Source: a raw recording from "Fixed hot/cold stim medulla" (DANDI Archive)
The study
The authors image neurons of the medulla (hindbrain) in live larval zebrafish by two-photon microscopy while the water flowing past is warmed and cooled, to ask how these neurons represent hot and cold.

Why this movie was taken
It is one of many planes, recorded one after another, each with its own run of the temperature sequence; it was not chosen for what it shows. Fish 90, 5 days old, nac -/-; Elavl3-H2B:GCaMP6s, plane index 16; the field may include neighbouring regions. The calcium indicator sits in neuronal nuclei: each small spot is a nucleus, brighter when its neuron is active. One grey panel, 0-1068 s, 171 frames, each a 6.3 s average, so fast events are blurred; 0.893 µm pixels. Approximate water temperature: about 25 °C at start; cools to 18.9 (28-78 s); warms to 25 (78-102 s), 30.5 (136-161 s) and, after a dip, 33.4 (195-216 s); near 32.4 until 319 s; cools to 18.6 (319-416 s); warms to 24.9 (497-542 s) and 32.2 (625-661 s); cools to 25.7 (733-808 s) and 18.5 (868-924 s); warms to 28.6 (971-1006 s); cools to 25.3 (1023-1051 s); warms to 30.2 by the end. Smoothed, fixed contrast, no motion or bleaching correction; the focal plane may drift and the picture may be rotated or mirrored.

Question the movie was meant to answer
Does the brightness of nuclei in this plane change with water temperature, and if so, which ones, when and where?

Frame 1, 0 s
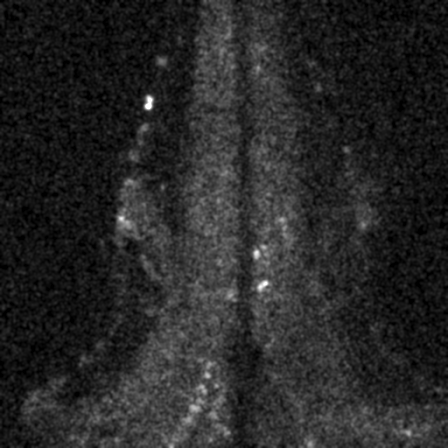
The hindbrain of a 5-day-old zebrafish is near rest, with most of its neurons showing only low calcium while the water is about 25 °C. Two columns of densely packed neurons flank the dark midline and broaden toward one end of the field; which end faces the head cannot be settled from this frame alone. Elavl3-driven, histone-tethered GCaMP6s places the indicator in neuronal nuclei, so a spot brightens when firing raises calcium and that rise reaches the nucleus. The signal lags and outlasts the spikes by seconds.

In larval zebrafish, trigeminal and other somatosensory neurons are known to carry temperature signals into the hindbrain, where circuits can encode warm or cold level, its rate of change, or the swimming it provokes. Repeated cooling and warming will test which of these, if any, appears in this plane.

Already standing out are a few nuclei beside the midline on one side and a loose cluster across it, near the broad end. They are probably spontaneously active, though high indicator expression would look the same. The very bright doublet lateral to the neural columns may be a peripheral cell or autofluorescence. One frame cannot link any of them to temperature.

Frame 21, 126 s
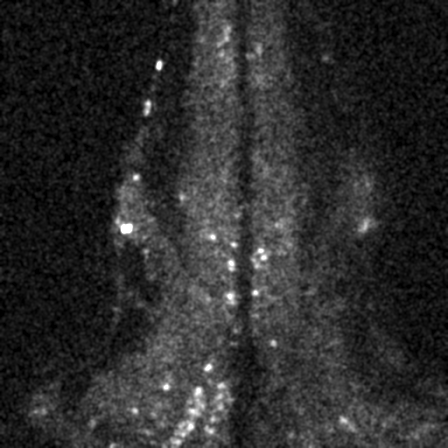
Many hindbrain neurons became active together late in this interval, after the first cold step had drawn only a weak, brief response. As the water fell to about 19 °C, more nuclei stood out in the broad-end cluster and that tissue brightened by about a fifth, peaking at 63-75 s and gone by 101 s during rewarming. That suits a transient response to falling temperature, or to a swim it provoked. The spots beside the midline waxed and waned without following temperature.

Between 107 and 126 s, nuclei lit up on both sides of the midline, more scattered ones appeared, and the broad-end cluster brightened into two rows. One cell in the lateral group, probably a cranial sensory ganglion, also brightened strongly. The water was then holding near 25 °C, before the listed warming to 30.5 °C, so simple heat coding is a poor fit. A swim or struggle engaging premotor and sensory neurons is possible, but so is a delayed response to rewarming. The lateral doublet dimmed as its neighbour brightened and the midline pair changed shape, so a focal shift may have brought some nuclei into view.

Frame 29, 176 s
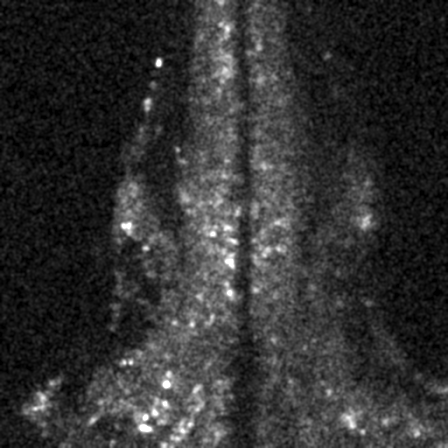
Hindbrain neurons became more widely active during the first warming, with a general rise at the broad end and successive groups of cells joining or leaving. The broad-end tissue brightened from about 1.3 to 1.6 times its starting level between 138 and 176 s, the first population change that runs with heat, although it had already begun to rise at 126 s near 25 °C. Within it, the two rows faded by 132 s, while a more lateral cluster in the same column brightened by 132-144 s and stayed active. It is the better candidate for warm-related drive.

Paramedian neurons on both sides of the midline were recruited by 144 s, weakened by 151-157 s as the water continued to warm, then recovered by 170-176 s, most strongly on one side. Such waxing and waning suits repeated motor or arousal events, perhaps promoted by heat, better than a steady warmth code. At 176 s many nuclei brightened in the same column, including toward its narrow end, and in lateral tissue at the broad end. The tissue had also shifted slightly, so a focal change may explain part of this late spread.

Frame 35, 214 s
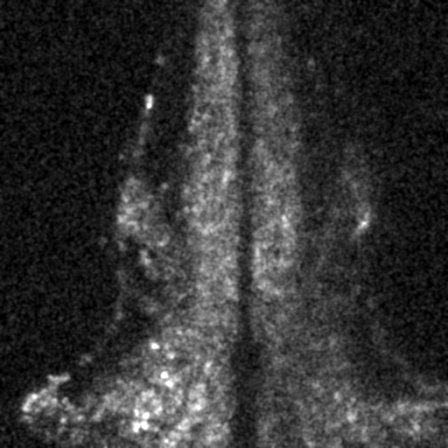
The fish probably moved, or its brain shifted, near the peak of the second warming, so the apparent silencing of paramedian neurons at 214 s should not be read as heat inhibition. Between 207 and 214 s, the paramedian nuclei, the bright ganglion cell and one of the beaded peripheral cells vanished together while the ganglion changed outline. Such unrelated cells are unlikely to stop firing at once, especially with slow nuclear calcium; a new focal plane explains it better. A heat-evoked struggle could cause this, but swimming is not visible.

The broad end did the opposite: its tissue reached about twice its resting brightness, and its lateral tip more than twice, as the water passed 33 °C. The jump itself owes something to refocusing, but the broad end had been climbing since 126 s, and other planes of this fish brighten at the same point of their own runs, so heat-driven firing is probably part of it.

Before the shift, paramedian neurons on one side stayed active through the temperature dip, strongest around 188-195 s, then weakened by 201-207 s as water rewarmed. Their partners across the midline fluctuated. This again argues against a simple warmth-level code in those cells. Nuclei seen from 214 s may not be the same ones.

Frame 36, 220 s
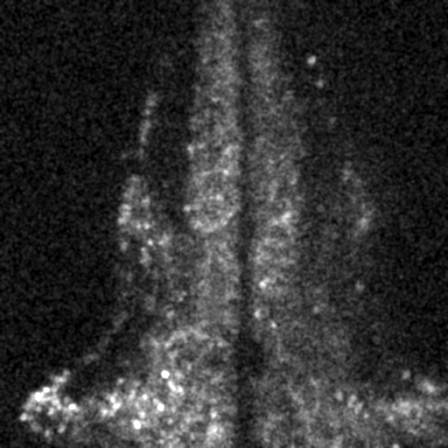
The brain is still settling into a different optical plane at the hottest point of the sequence, about 33 °C, so individual nuclei that appear or vanish in this interval cannot be read as switching on or off. The lateral doublet is gone, the ganglion has a new internal pattern, curved bands of nuclei have appeared within one neural column and at its broad end, and small peripheral cells have appeared on the opposite side. Anatomy changing on both sides within one 6 s frame points to tissue movement in depth, probably from continued swimming or struggling, or from warming of the preparation; neither can be seen directly.

The regional level is more informative. The broad end stays about twice as bright as at rest, with many active nuclei, and its lateral tip remains more than twice as bright. A few bright nuclei hold nearly the same places while a bright neighbour disappears. The same region is also about twice its cold level in a neighbouring plane of this fish at this stage, so heat is probably driving these neurons, although newly imaged cells must contribute. The cooling after 319 s can test this.

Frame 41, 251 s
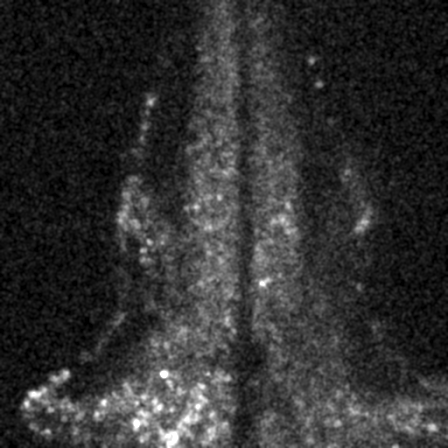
Hot water at about 32-33 °C holds the broad end of this hindbrain plane in a raised state, about twice its resting brightness, although individual nuclei come and go within seconds. One broad-end nucleus dims around 226-232 s and recovers, and one paramedian nucleus across the midline persists. Both may be driven by sustained heat, but tonic activity or high indicator expression would look the same for any single cell.

A pair of nuclei beside the midline, on the broad-end cluster's side, appears at 226-232 s, is lost at 239 s, returns at 245 s and fades by 251 s, all in near-constant heat. Brief motor-related bursts could do this, but the ganglion's internal pattern also varies, so the brain is probably still shifting slightly in depth. The curved bands at the broad end break up too, probably for that reason.

The lateral tip peaks near 239 s and is dimmer by 251 s, while nuclei nearer the midline at the broad end are brighter. That could be activity passing between groups, or newly focused cells.

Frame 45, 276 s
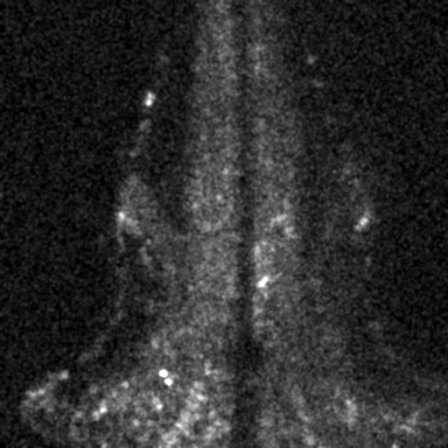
The heat-raised signal at the broad end begins to subside while the water stays near 32-33 °C. Its tissue falls from about twice to about one and a half times its resting brightness between 251 and 276 s, and the lateral tip falls with it. Other planes of this fish also decline during the same hot hold in their own runs, so adaptation to sustained heat is the likelier main cause, with focal drift adding to it.

Much of the cell-by-cell flicker looks like the brain rocking through the focal plane. The broad-end nucleus fades at 258 s, is lost at 264 s and is back at full brightness by 270 s, while the paramedian nucleus across the midline does roughly the reverse, strong at 264 s, weak at 270 s and strong again at 276 s. Nuclear GCaMP6s usually clears over many seconds, and neighbouring texture and the ganglion change in the same frames, so alternating focus explains this better than opposing firing.

A nucleus beside the broad-end one and a beaded peripheral cell stand out most at 276 s; they may be newly active, but neither can be tied to temperature.

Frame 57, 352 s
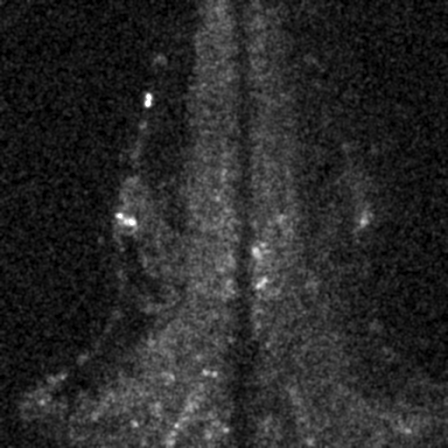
Broad-end neurons lose most of their remaining heat-related signal as the water begins to cool. The decline has two stages. Under constant heat the tissue had already sunk to about 1.4 times its resting brightness by 289-314 s, which suits adaptation. It flares to 1.7 at 327 s, still shows many bright nuclei to 339 s, and is nearly back to rest by 352 s, about half a minute after cooling starts. The lateral tip follows the same course. Loss of warm drive, delayed by slow nuclear calcium, fits this second fall, though a focal shift could contribute; it needs to persist through cooling and reverse on rewarming.

Individual cells give a less orderly picture. The bright broad-end pair is lost by 289 s, returns at 333-339 s and fades by 352 s; a different pair nearby peaks at 327 s. Across the midline, one paramedian nucleus dims at 327 s and recovers, while a second, clear at 314 s, follows a similar course. Bursts or rocking focus remain likely.

Two ganglion cells brighten by 314 s and stay bright apart from a brief dip near 333 s, as does the peripheral doublet. Their rise begins slightly before the listed cooling, so cold-sensitive firing is only a guess.

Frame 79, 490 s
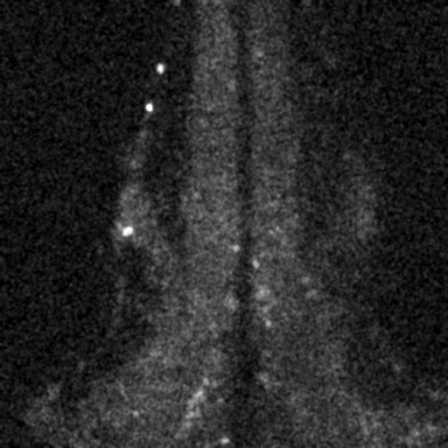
Cooling to about 18.6 °C leaves this part of the hindbrain at its quietest, which supports the idea that the broad end lost a warm drive. By 365-377 s its tissue is within about a tenth of its resting brightness, and from 427 s, with the water held cold, it stays at the lowest level so far, as do the lateral tip and both neural columns.

One small transient interrupts the fall. A pair of broad-end nuclei appears by 396 s, with one still bright at 421 s, while several neighbours and the broad-end tissue across the midline also brighten. By 446 s most of this signal has faded while the water is still cold. A similar brief rise came near the end of the first cooling, so recruitment by falling temperature, or by a cold-evoked swim, would fit.

Across the midline, the lower paramedian doublet is strongest at 396-421 s and fades by 465-490 s, again suggesting a response to cooling rather than to cold level. These cells were probably active in heat too, so they are not cold-specific.

The ganglion cells fade at 421 s, and one is bright again at 490 s as a second peripheral cell lights up, before the listed rewarming. The tissue has meanwhile slid along the body axis, so depth drift could contribute to all these changes.

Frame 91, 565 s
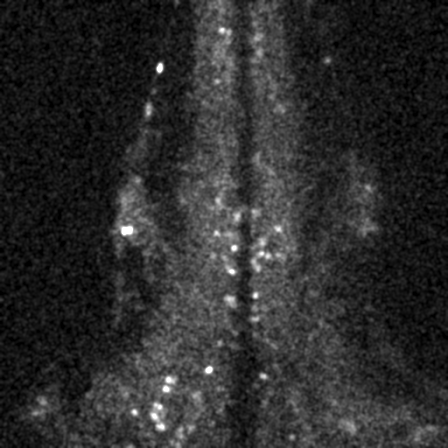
Hindbrain neurons on both sides of the midline become active together, after warming from cold to about 25 °C rather than during most of it. Few respond through 528 s, but by 553 s paired paramedian groups are bright, and by 565 s more join them, along with narrow-end nuclei and a string of broad-end neurons.

A similar recruitment followed the first rewarming to 25 °C, at 107-126 s, so a delayed response to recovery from cold now deserves more weight than my earlier guess of a chance swim. A swim triggered by rewarming would also fit, and slow nuclear calcium adds some lag.

Focus remains a concern: around 540 s the bright ganglion cell disappears and the paramedian nuclei on the opposite side are replaced, suggesting a depth shift, perhaps towards the early plane. Yet recruitment continues between 553 and 565 s among nuclei that largely hold their positions, so probably much of it is real firing. The opposite ganglion also brightens slightly, which could be sensory drive or focus.

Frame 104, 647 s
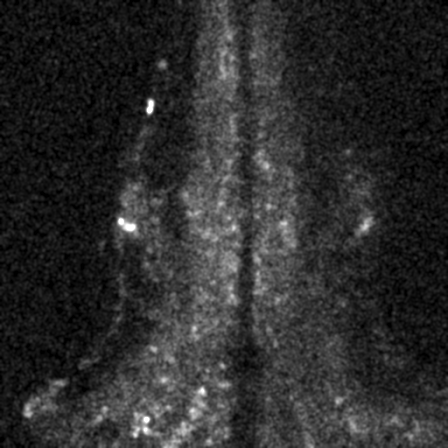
The paramedian neurons recruited after recovery from cold stay active for about a minute, then quieten while the water is still near 25 °C. Their groups on both sides and the narrow-end nuclei peak at 572-578 s, fade gradually, and are down to about half by 610-622 s, just before the listed warming begins at 625 s. Such persistence favours prolonged arousal, repeated swimming or a slow after-effect of rewarming over one brief swim. The remnant is nearly gone by 647 s as warming proceeds, which gives no support to my suggestion that heat promotes paramedian activity.

The late loss is less secure because the plane is moving: the two beaded peripheral cells swap prominence, the ganglion changes outline and a nerve-like strand appears. One broad-end nucleus repeatedly vanishes and returns, too fast for nuclear calcium alone.

The original broad-end string weakens, and by 647 s different nuclei nearer the midline are bright. The broad end as a whole eases from about 1.4 times its cold level at 591 s to about 1.25 at 641 s. The opposite ganglion brightens during warming, at 635-647 s. Heat-driven sensory firing is possible there, but refocusing would look similar.

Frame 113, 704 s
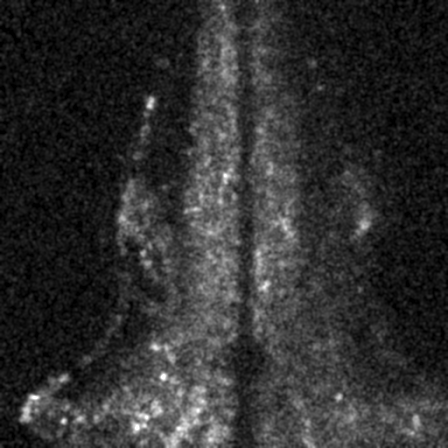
The broad end brightens again as the water reaches and holds about 32 °C, repeating the response to the first heat. Its tissue climbs steadily from about 1.25 times its cold level at 641 s to about 1.65 at 704 s, the broad end across the midline rises too, and the lateral tip, brighter from 654-666 s, reaches about twice its cold level. A tissue shift that recurs with heating contributes, but a slow rise on both sides, seen also in other planes of this fish during this heating, makes heat-driven firing the likelier main cause. The test is whether it falls after 733 s.

Neurons beside the midline also became active late in the warming, so I was too quick at 647 s to discount heat as a drive. At 653 s small groups appear at matching levels on both sides. The broad-end cluster's side fades over the next frames, while its partners across the midline strengthen, with a doublet peaking by 678 s and weakening by 704 s although the water should still be hot. That suits a response to warming, or a swim it provoked, better than a steady heat-level signal.

The plane is probably moving: the bright ganglion cells fade by 685 s as a string of smaller nuclei appears there, and a broad-end pair vanishes at 678 s, then returns.

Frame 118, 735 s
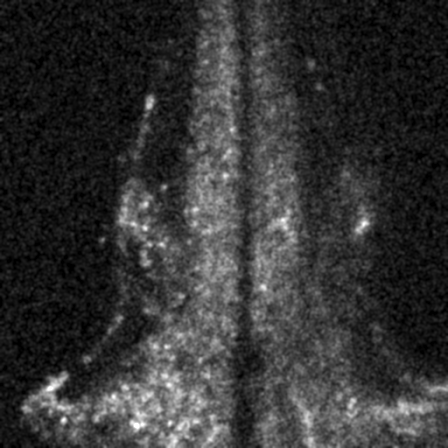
Broad-end neurons are at their most active of this second heating as the hot hold ends: their tissue stays near 1.75 times its cold level from 716 to 729 s, at constant temperature. The first hot hold saw a decline instead, so neither steady tracking nor simple adaptation describes both. The bright pair is strong from 710 to 722 s and the paramedian cell across the midline stays visible to 729 s, so its weakening by 704 s was not a lasting decline. A midline pair visible at 716 and 729 s but not at 722 s suggests rocking focus.

The large change at 735 s is best read as the brain moving in depth. In that one frame, the bright broad-end pair disappears, its neighbours become a field of many moderate nuclei, the ganglion reveals a different set of small nuclei, and band-like tissue appears at the opposite broad end. Cooling has barely begun, so loss of warm drive is unlikely to act so fast through slow nuclear calcium; movement, perhaps a swim, fits better.

The lateral tip dimmed by 729 s, still in heat, and now shows different structure, so the tissue level over the next minute is a safer cooling test than that one structure.

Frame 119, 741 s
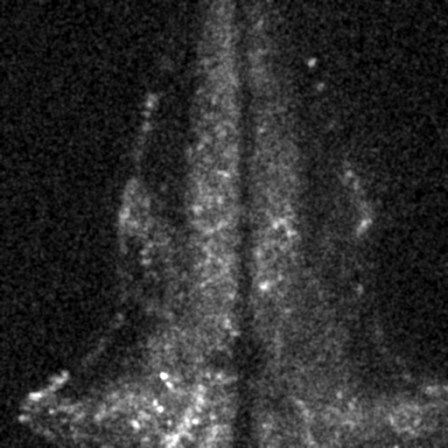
The brain is still moving through the imaging plane as cooling begins, so this interval shows no clear neural response to falling temperature. Within one 6 s frame, the many moderate nuclei at the broad end blur into smooth tissue, while a very bright pair, a second pair beside it and a branching band of nuclei appear. The ganglion on that side loses its distinct small nuclei as the opposite one resolves into a longer string. Unrelated tissues trading detail this fast points to depth change, perhaps from continued swimming.

If the upper bright pair is the one lost at 735 s, its quick return supports focus rather than silencing, and those neurons may still hold high calcium from the hot period.

Across the midline, one paramedian nucleus brightens almost in place, as does a small group further toward the narrow end. These are better candidates for real firing, but their neighbours are also sharper, so focus could explain them too. The lateral tip stays bright; with cooling barely begun, that does not yet test warm drive.

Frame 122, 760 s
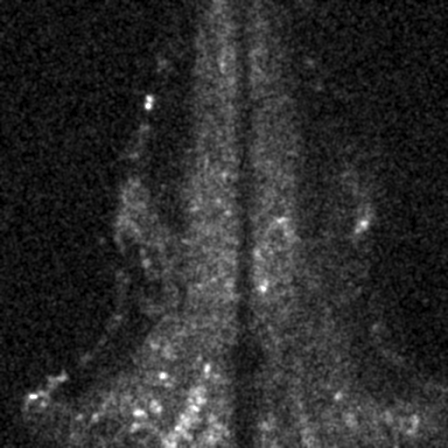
The broad end starts to lose signal as the water cools to about 30 °C. Its tissue drops from about 1.75 to about 1.5 times its cold level between 742 and 760 s, the lateral tip from about twice to 1.6 times, and the broad end across the midline eases too. This is the fall expected if warmth had been driving these neurons, although the brain keeps shifting in depth. The neural columns change little.

Individual cells diverge. The upper broad-end pair strengthens at 748 s, then loses one member by 760 s. A pair nearer the midline appears at 754 s, and one of its nuclei stays bright. Falling temperature might drive the newcomer, but the neighbouring band of nuclei weakens at 748 s and then returns, so refocusing is as likely.

Across the midline, the bright paramedian nucleus is joined at 748 s by a neighbour and a faint row along the midline, most of which fades by 754-760 s. A short motor-related burst is possible, though that loss is fast for nuclear calcium.

The peripheral doublet lights up by 754 s as the small cells on the opposite side fade, reversing the exchange seen at 220 s in heat. Temperature-linked tissue movement could explain both; cold-sensitive firing remains a guess.

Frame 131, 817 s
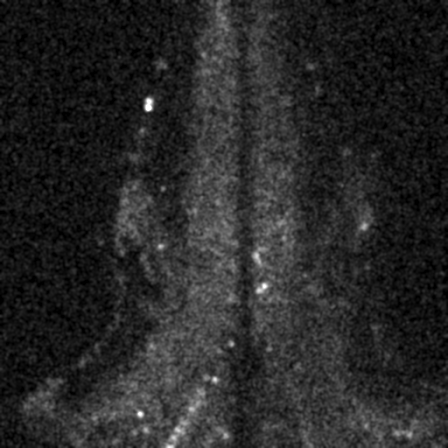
Broad-end neurons continue to lose signal as a group as the water cools to near 25.7 °C. Their tissue slides from about 1.5 times its cold level at 767 s to 1.3 at 779 s, 1.2 at 792 s and 1.1 by 817 s; many nuclei stay bright through 779 s and are mostly gone by 792 s. The lateral tip and the broad end across the midline fade in step. A smooth fall over more than a minute on both sides, following the same course after each of two heatings, is best explained by loss of warm drive filtered through slow nuclear calcium. The tissue becomes smoother as nuclei vanish and one returns sharply in place at 817 s, so a depth shift adds to the loss of detail.

The neurons are now far quieter than they were near 25 °C after the last cold step, so recent thermal history matters as well as temperature.

The paramedian neurons across the midline do the opposite. They are lost at 766 s, but by 779 s two groups are bright, and both persist in place to 817 s. Neurons in this region also strengthened during the earlier cooling to 18.6 °C, so recruitment by falling temperature gains some support. Their persistence argues against a single brief swim, though the abrupt loss and return could be focus.

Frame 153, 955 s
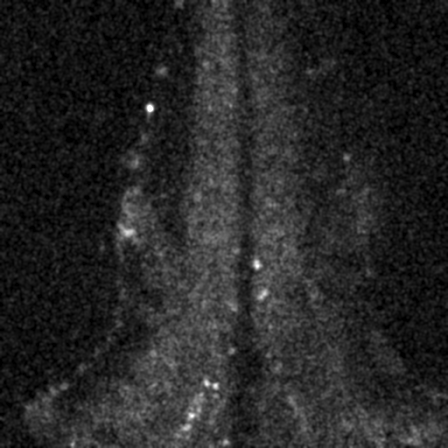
The hindbrain stays near its quietest through this cooling, with only a faint, brief rise of about a tenth at the broad end, greatest at 905-918 s as the water nears its coldest. Small rises also came late in the two earlier coolings, so a weak transient response to falling temperature is plausible; there is no sustained cold response here.

A probable sensory ganglion neuron on the broad-end cluster's side changes more. It is dim at 842 s, barely brighter by 861 s, bright at 886-892 s during the cooling to 18.5 °C, weaker at 899-905 s, bright again at 911-930 s and fading from 943 s while the water is still cold. Firing driven by falling temperature would fit in part. However, this cell was bright in many earlier phases, warm and cold, and the peripheral beads change with it at 861-892 s, so it is a weak cold candidate and movement contributes.

Paramedian neurons across the midline remain active through the hold near 25.7 °C and into the cold, which weakens my 817 s idea that falling temperature recruits them; tonic activity fits better. Their lower doublet fades at 886 s as partners opposite appear, then returns by 930 s, so focus may explain that exchange. A broad-end pair near the midline is bright at 930-955 s, probably cold-evoked firing or refocusing.

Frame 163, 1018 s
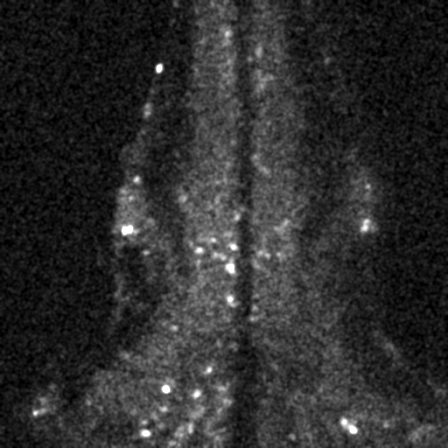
Recovery from cold again ends with widespread hindbrain activity, the third such match after 107-126 s and 553-565 s. Few neurons respond through most of the warming, and the paramedian pair across the midline weakens by 999 s. By 1018 s, about 12 s after the listed warming ends, paramedian groups on the broad-end cluster's side, narrow-end nuclei, broad-end cells on both sides and the lateral tip are bright. The repeated lag favours a rewarming-evoked arousal or swim over chance, although slow nuclear calcium delays the readout.

The ganglion cell leads: dim through 986 s, bright at 999 s and brighter by 1005 s, before the central recruitment. That order would suit sensory drive, but it undercuts my 955 s cold-response reading; this cell, if the same one, may respond to temperature change in either direction. The opposite ganglion joins by 1018 s.

Depth movement still contributes: at 1018 s separate nuclei replace the broad-end band and a peripheral cell dims, so some recruits may be newly focused.

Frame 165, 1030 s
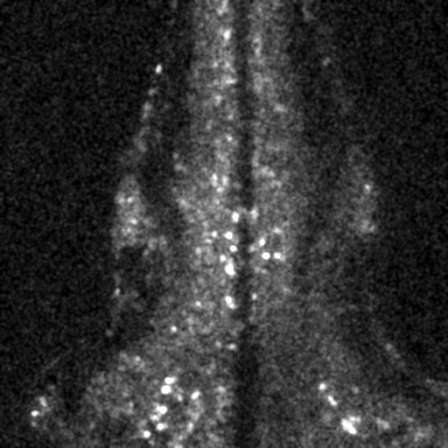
Hindbrain recruitment after rewarming is still spreading and now involves both sides of the midline, even as the water begins cooling from 28.6 °C. By 1024 s, paramedian neurons across the midline light up opposite those already active, and broad-end cells form a string on each side; by 1030 s, many more narrow-end nuclei stand out. This closely resembles the pattern at 553-565 s, although that followed warming only to about 25 °C. A shared arousal or motor network triggered by recovery from cold therefore fits better than coding of one temperature level. Whether the fish swam cannot be seen.

Several paramedian and broad-end nuclei hold their positions while neighbours brighten around them, so probably much of the spread is real firing. The latest narrow-end grain is less secure.

The bright ganglion pair fades at 1024 s and is lost by 1030 s while central activity grows. Sensory drive ending first would suit this, but many smaller nuclei replace the pair, so a depth shift is at least as likely, and the lead I noted at 1018 s remains tentative.

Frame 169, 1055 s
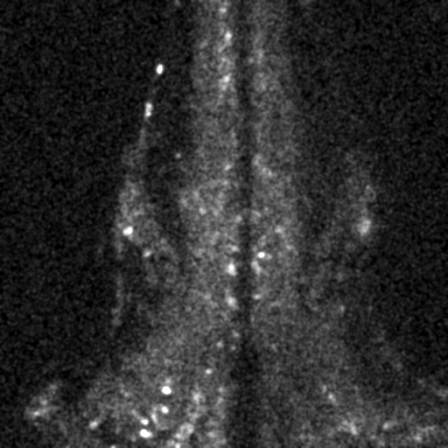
The hindbrain neurons recruited after rewarming now fall quiet on both sides of the midline as the water cools towards 25.3 °C. Paramedian groups are still bright at 1037 s, ease by 1043-1049 s and are down to about half or less of their peak by 1055 s. Two clusters on the broad-end cluster's side dim gradually in place, as expected when firing stops and slow nuclear calcium clears. The episode spent roughly 35-40 s above half its peak, shorter than the minute or so after 553 s. That earlier one faded near a steady 25 °C, so a self-limiting arousal or motor state remains plausible, but cooling may have shortened this one.

Across the midline, the broad-end string stays bright to 1043 s, then fades, while several original broad-end nuclei persist. The final loss partly reflects refocusing: the tissue is smoother at 1055 s and the beaded peripheral cells sharpen.

The ganglion pair is back by 1037 s and its opposite ganglion brightens too, so the pair's loss at 1030 s was probably focus rather than sensory drive ending. Both dim by 1055 s.

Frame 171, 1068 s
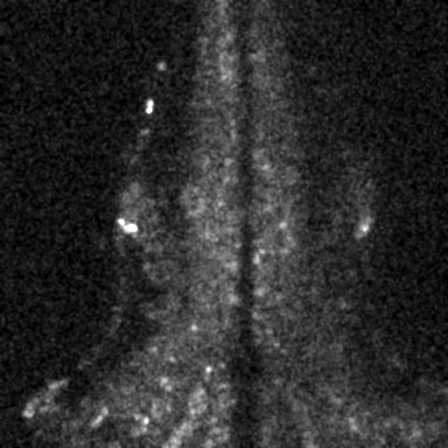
The hindbrain's paramedian neurons keep falling quiet even as the water rewarms towards 30.2 °C, so continuing cold cannot be what silences them; the recruited state probably ends by itself, perhaps hastened by the cooling just before. Groups on both sides dim stepwise through 1062 and 1068 s, nearly in place, as calcium clearance would produce.

The ganglion does the opposite: its single bright cell gains a bright neighbour by 1062 s and the pair intensifies at 1068 s, with a weaker rise in the opposite ganglion. Ganglion signal also rose in the warming near 999 s, before central recruitment, so warming-driven sensory firing gains support.

The lateral tip also brightens in this last warming, to about 1.4 times its cold level, while the rest of the broad end is still subsiding from the episode; the recording ends too soon to see whether it climbs again. Depth movement limits single-cell readings: bright broad-end nuclei fade, one nearer the midline is lost at 1062 s and returns, and a peripheral cell dims. Overall, two changes repeat in this plane: delayed recruitment after recovery from cold, and a broad-end rise in strong heat that falls on cooling. No single nucleus can be followed through both.

